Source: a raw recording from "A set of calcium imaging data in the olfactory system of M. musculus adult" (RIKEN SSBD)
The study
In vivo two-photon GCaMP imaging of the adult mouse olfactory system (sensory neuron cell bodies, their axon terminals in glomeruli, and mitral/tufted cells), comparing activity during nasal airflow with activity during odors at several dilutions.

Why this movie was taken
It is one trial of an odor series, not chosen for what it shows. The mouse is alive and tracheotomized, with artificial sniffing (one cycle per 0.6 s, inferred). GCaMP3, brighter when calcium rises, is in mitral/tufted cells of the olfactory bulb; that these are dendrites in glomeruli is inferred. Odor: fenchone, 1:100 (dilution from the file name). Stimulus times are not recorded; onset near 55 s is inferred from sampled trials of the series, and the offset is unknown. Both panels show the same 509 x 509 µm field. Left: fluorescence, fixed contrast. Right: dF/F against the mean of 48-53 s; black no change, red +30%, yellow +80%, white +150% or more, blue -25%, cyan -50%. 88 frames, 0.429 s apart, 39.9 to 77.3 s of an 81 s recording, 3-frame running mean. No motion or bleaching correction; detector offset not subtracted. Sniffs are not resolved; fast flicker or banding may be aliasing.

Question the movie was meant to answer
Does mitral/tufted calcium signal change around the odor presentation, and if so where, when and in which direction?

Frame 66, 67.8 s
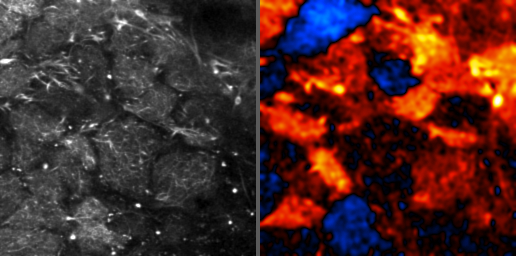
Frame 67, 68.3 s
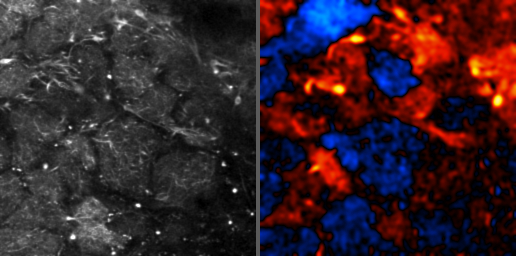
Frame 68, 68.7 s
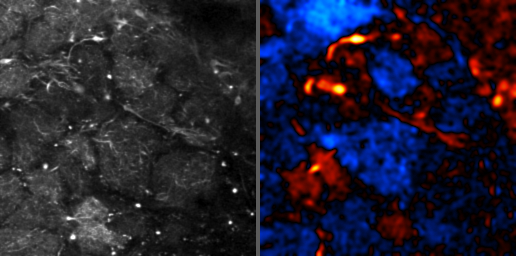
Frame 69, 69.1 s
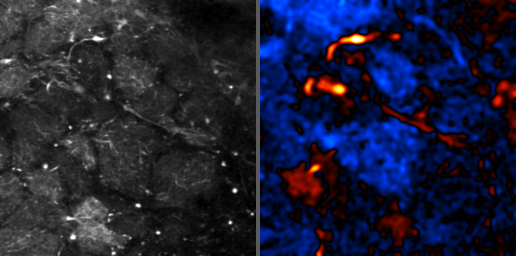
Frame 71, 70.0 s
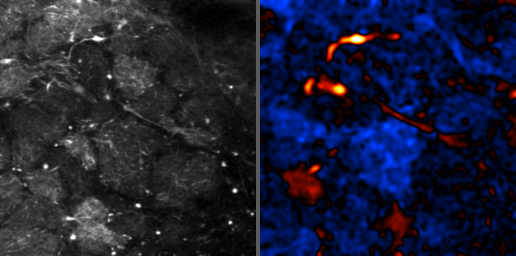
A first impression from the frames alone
One cell fires a steep, long-lasting OFF response as the tufts collapse. Seen: the cell is only modestly raised late in odor (about 45% at 67.4 s in the notes). It climbs to about 135% by 69.1 s while surrounding glomeruli fall, and it is still near 130% at 77.3 s. Soma and process stand out in raw fluorescence as well as in dF/F. The notes report the same event in two other fenchone trials. Established: OFF responses are a small minority among juxtaglomerular cells in other work (PMC3578271). Inference: release from odor-driven inhibition or a plateau potential could hold calcium high for 9 s after a stimulus ends. A plateau this long is harder to explain than the OFF rise itself. Whether the cell is an external tufted cell or another type is unknown.

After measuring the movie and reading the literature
One bulb cell lights up when odor stops
In the smell centre of a living mouse, one nerve cell that shows little response of its own during most of a fenchone odor brightens sharply as the odor response ends and stays bright for about nine seconds, until the movie ends, in all three trials examined; what makes it do so is untested.

What cannot be tested comes first: one odor duration, no valve-only trials, no stimulus times and no identification of the cell. The claim is therefore about one cell in one mouse, seen in 3 of 3 fenchone trials, and its cause is open.

As the odor response ends, a spindle-shaped neuron with a curved process about 75 um long brightens. In the main trial its soma goes from 51% to about 200% above baseline; the same cell repeats this in both other trials, with half-rise at 68.27, 68.19 and 68.17 s. Odor-activated glomeruli lose half their signal at 67.6-68.4 s; which comes first is below the time resolution. Shift is at most 0.35 px, inert puncta change -3%, and the rest of the image correlates at 0.98-0.99 with baseline. The trials are separate recordings (residual correlation 0.00-0.04).

Two parts of the first description change. The moderate rise during odor belongs mostly to an odor-activated neurite overlying the soma. Unmixing leaves the cell near baseline for most of the odor, with a weak ramp to about 0.1 of its later level before offset in 3 of 3 trials. The flat plateau is partly display clipping: unclipped soma pixels fall to 0.71-0.78 of peak by 77.3 s and the process to 0.36-0.53. Three of three glomeruli measured reach baseline within about 1.5 s in every trial.

The best reading is an odor-offset response in one probably tufted-type cell (about 78%). Several results go against the stronger readings. The pre-offset ramp is compatible with a slow delayed response. There is no consistent dip below baseline, so release from inhibition is not shown. A neighbouring odor-ON cell at (79,89) also decays slowly, halving only at 75.1-76.4 s in 3 of 3 trials, and the soma decays more slowly than the process; so the long tail may be slow calcium clearance rather than a plateau potential or firing. A valve or airflow cue is not excluded.

OFF cells are known. The nearest paper, PMC3578271, reports 3% of responding juxtaglomerular cells as OFF and confirms it with three odor durations. PMC4219419 found none in almost 1000 external tufted cell-odor pairs. What is left as new is a single example under a mitral/tufted label with a tail of about 9 s after a long odor. The source paper could not be opened, so whether Fig. S4 shows it is unknown. Deciding tests: vary odor duration, run valve-only trials, fill or patch the cell.

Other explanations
1. Focus shift revealing a bright cell: puncta -3%, image correlation 0.98-0.99, 3 of 3 identical. About 2%.

2. Delayed ON response at a fixed latency of about 12-13 s: not excluded, one odor duration only. The 3 of 3 pre-offset ramp is compatible with it; the steep step coinciding with glomerular collapse is against. About 10%.

3. Valve or airflow cue instead of odor removal: not testable. No comparable jump at odor onset is mild evidence against. About 10%.

4. Tail due to slow calcium clearance or buffering, not continued firing: FOR, soma slower than process (0.71-0.78 against 0.36-0.53 of peak) and a second slow cell, 3 of 3; AGAINST, the thin process itself has tau 8-10 s. About 40% as an explanation of the tail only; it does not explain the rise.

5. Spontaneous burst coinciding by chance: same time in 3 of 3, flat baseline 40-55 s. Below 2%.

6. Display clipping: explains the flat top, not the rise.

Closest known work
NEAREST: PMC3578271 (opened), two-photon imaging of mouse juxtaglomerular cells: 3% of responding cells are OFF, offset locking shown by three odor durations, and 4 of 7 inhibited cells rebound. Same: an offset rise in a glomerular-layer cell. Differs: synthetic dyes, unselected cell types, typical 2 s pulses, OFF rise called transient. Left as new: one example under a mitral/tufted label, after a roughly 13 s odor, with a tail of about 9 s.

PMC4219419 (opened): anesthetized mouse, 1 and 15 s odors. No OFF responses in almost 1000 external tufted cell-odor pairs; mitral cells occasionally, glomerular interneurons rarely. This cell is an exception only if it is an external tufted cell, which is untested; their analysis window ended 2 s after odor.

PMC6397952 (opened): some M/T units signal concentration decrements; spikes, sniff-scale.

PMC4294165 (opened): sustained firing in accessory-bulb, not main-bulb, mitral cells; a mechanism lead only.

PMC4254087 (opened at odor passages only): rat mitral cells fire spontaneous bursts over 100 s (abstract); responsiveness to odor depends on burst state. Not offset-locked in what was read.

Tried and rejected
Motion or focus: rejected. Bleaching: rejected, inert puncta -3%. Duplicate or spliced trials: rejected, residual correlation 0.00-0.04. Single-trial accident: rejected, 3 of 3. Genuine moderate odor-period rise: largely rejected, except a weak late ramp. Strict plateau: rejected. Suppression below baseline during odor: not supported consistently. Local-annulus subtraction of the process: not used, its background lies in odor-activated neuropil. Tail unique to the OFF cell: rejected, cell (79,89) is slow too; outside these two cells only 0.3% of strongly ON pixels keep more than half their late signal at 70-72 s.

Processing: the 3-frame mean can smear a step by about 0.4 s, so it could contribute to frame 66-67 timing, but not to a ramp 2 s earlier or a 9 s tail. Clipping flattens the top. The excerpt ends at 77.3 s, so the full decay is unseen. No projection or trial averaging was applied to the single-trial traces.

